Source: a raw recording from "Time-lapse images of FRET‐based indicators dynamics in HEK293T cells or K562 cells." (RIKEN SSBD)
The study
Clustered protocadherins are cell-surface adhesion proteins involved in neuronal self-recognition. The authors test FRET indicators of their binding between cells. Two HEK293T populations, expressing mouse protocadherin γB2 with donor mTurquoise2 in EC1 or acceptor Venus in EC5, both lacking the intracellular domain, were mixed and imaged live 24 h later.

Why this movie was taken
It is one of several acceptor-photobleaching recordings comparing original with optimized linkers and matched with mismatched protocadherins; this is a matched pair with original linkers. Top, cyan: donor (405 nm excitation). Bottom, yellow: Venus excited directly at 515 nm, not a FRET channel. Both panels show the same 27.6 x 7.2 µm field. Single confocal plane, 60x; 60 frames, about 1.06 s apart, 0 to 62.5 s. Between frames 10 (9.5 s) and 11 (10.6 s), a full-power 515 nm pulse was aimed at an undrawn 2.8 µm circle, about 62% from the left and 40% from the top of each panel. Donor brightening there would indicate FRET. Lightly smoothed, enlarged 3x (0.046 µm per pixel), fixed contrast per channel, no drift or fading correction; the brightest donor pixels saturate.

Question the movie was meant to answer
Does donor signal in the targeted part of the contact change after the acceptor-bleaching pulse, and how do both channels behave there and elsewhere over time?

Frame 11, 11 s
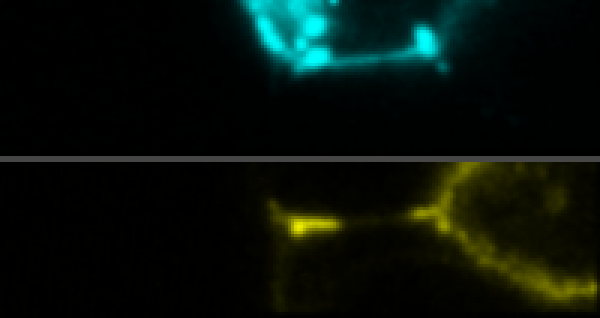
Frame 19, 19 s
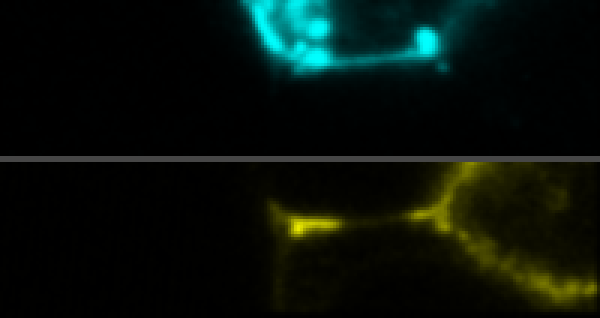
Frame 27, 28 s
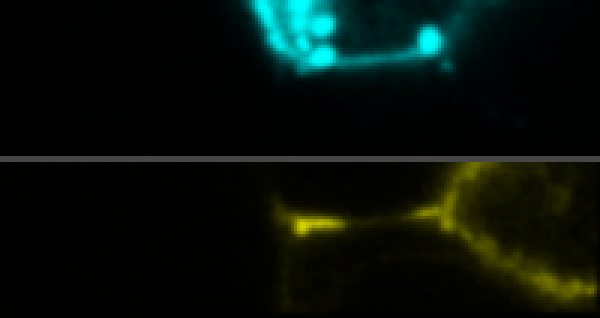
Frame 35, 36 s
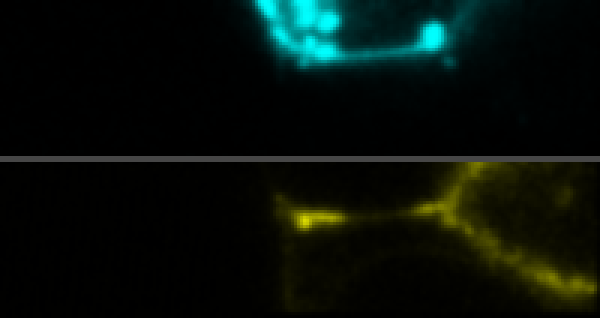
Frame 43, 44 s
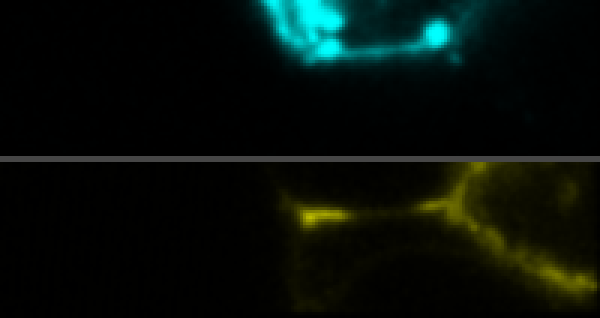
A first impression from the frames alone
ΓB2 without its intracellular domain is almost immobile in the contact. Frames: the pulse opens a Venus gap of about 3 µm that keeps its length and stays dark for about 52 s, and its near edge blurs by only about 0.2 µm. Knowledge: a freely diffusing membrane protein would partly refill such a gap in this time, and cytoplasmic tethering through the deleted domain is ruled out. Inference: ectodomain trans/cis assembly or crowding probably holds Venus-γB2 in a solid-like sheet. The FRET recording thus doubles as an unplanned FRAP experiment. A bleached column above and below the plane, or a short unbleached reserve at the ends, could also slow refilling.

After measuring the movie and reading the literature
Tailless protocadherin γB2 barely moves within cell contacts
After a 3 µm stretch of a cell-cell contact was bleached, four of five measurable recordings regained about 2% or less and the fifth about 8% of the lost fluorescence in some 50 seconds, although this protocadherin lacked the tail that could anchor it inside the cell.

The missing tests come first: no movie bleaches a binding mutant, full-length γB2 or a substantial free membrane, so what holds the protein is untested. What is seen is the lack of movement.

The pulse meant to test FRET also bleaches a stretch of the contact, which makes the movie a recovery experiment. In the main movie the Venus gap is 3.57 µm long just after the pulse and 3.62 µm at the end, and its left edge widens only from sigma 0.40 to 0.44 µm. The core regains about 2-3% of the lost signal after correction for fading. Drift was registered on the donor.

To learn what mobile protein would look like, diffusion was computed on each movie's own post-bleach images and measured in the same way. Protein moving at 0.124 µm²/s would regain 59-68%. Four of five measurable contacts regain 0.5-2.3%, which limits effective diffusion to about 0.005 µm²/s or freely mobile protein to about 5%. The fifth, an optimized-linker contact that drifts and fades strongly, regains 7.9%, or about 15% mobile. A sixth keeps a dark end but deforms too much to measure. Whole-profile fits are less strict, allowing 4-32% mobile protein at 0.1 µm²/s.

Neither a bleached column in depth, a short reserve nor fading is sufficient, since the computed control contains all three. Light smoothing, the single plane and display clipping could not keep a gap dark either; smoothing would blur its edges. Donor brightening also stays in the gap in all five, so a second channel agrees.

The likeliest cause, by inference, is ectodomain assembly: trans bonds between cells joined by cis bonds within each membrane. The intracellular domain is absent, and γB4 without it forms ordered zigzag arrays at HEK293 contacts (PMC11830823), the nearest known result. By contrast LI-cadherin recovers in HEK293 contacts (PMC3478510) and tailless E-cadherin is not specifically immobilised (PMC4728362). Crosslinking by the pulse and generic crowding remain possible. Faint free-membrane stubs brighten within seconds in two movies, a weak hint that γB2 moves outside contacts. "Solid-like sheet" goes beyond the data, because slow exchange of linked bonds would look the same.

The source paper (PMC8593154) probably plots the unrecovered Venus trace in Fig. 2d, but no passage found discusses mobility. The zipper model anticipates it (PMC8901172). What remains new is a live mobility limit for tailless γB2.

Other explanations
1. Bleached column above and below the plane: not sufficient. The computed control has no supply in z, yet D=0.124 refills by 0.59-0.68. 0.03.
2. Too little unbleached reserve: not sufficient. The computed control used closed ends and each movie's real reserve and would still show recovery. 0.03.
3. Fading hides recovery: no. Corrected recovery is 0.5-8%; uncorrected change is -0.021 to +0.011 of the pre-bleach level. 0.03.
4. Crosslinking or damage by the full-power pulse: not excluded. 0.1.
5. Generic crowding or membrane corrals at contacts: not excluded without mutants. Against it, LI-cadherin moves at 0.124 µm²/s in HEK293 contacts (PMC3478510). 0.13.
6. Linked bonds with slow turnover but no order: cannot be separated here from a lattice.
7. Free-membrane γB2 equally slow: the first reader's refuting test. Not tested properly. In 2 movies faint stubs inside the circle brighten by a few grey levels in 3-6 s, which is against it but weak: about 1 µm long and contaminated by contact glow.

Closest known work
Nearest: PMC11830823 (opened by passages): γB4 without its intracellular domain forms an ordered zigzag at HEK293 contacts, described as stably assembled. Same kind of tailless protein and contact; differs in isoform and fixed EM; no mobility found by word search. What is left as new is a live mobility limit for tailless γB2.
PMC8593154 (opened, source): same recordings, used for FRET.
PMC3478510 (opened by passages): LI-cadherin in HEK293 contacts recovers fully within minutes, D=0.124 µm²/s. Same cell type and approach, opposite outcome.
PMC4728362 (opened by passages): E-cadherin without its cytoplasmic tail falls to the non-specific immobile level and recovers faster; opposite outcome for an ectodomain alone.
PMC2500017 (opened by passages): Neuroglian at fly septate junctions recovers 25% in 160 s; same phenomenon, but dependent on partners and a cytoplasmic scaffold.
PMC8901172 (opened by passages): describes the cis/trans zipper model and liposome zippers; no FRAP passage returned.
PMC3847041 (opened, word search for FRAP found nothing): N-cadherin cis and trans mutants.

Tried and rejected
First registration script failed on an unsupported option and was rerun. Edge width alone was rejected as a measure of D: two edges narrowed, giving negative values (190222_08, and right edge of 190222_05), and Post 190214_01 gave 0.0035 on a deforming contact. The earlier claim of at least 90% immobile everywhere was dropped because of Post 190220_02 and the two-pool fits. Reversible Venus darkening as an explanation for the small early rise remains possible. Free-membrane stubs as internal control are only suggestive. PMC9407605 is not in the open collection. Four searches for protocadherin FRAP gave no mobility paper.

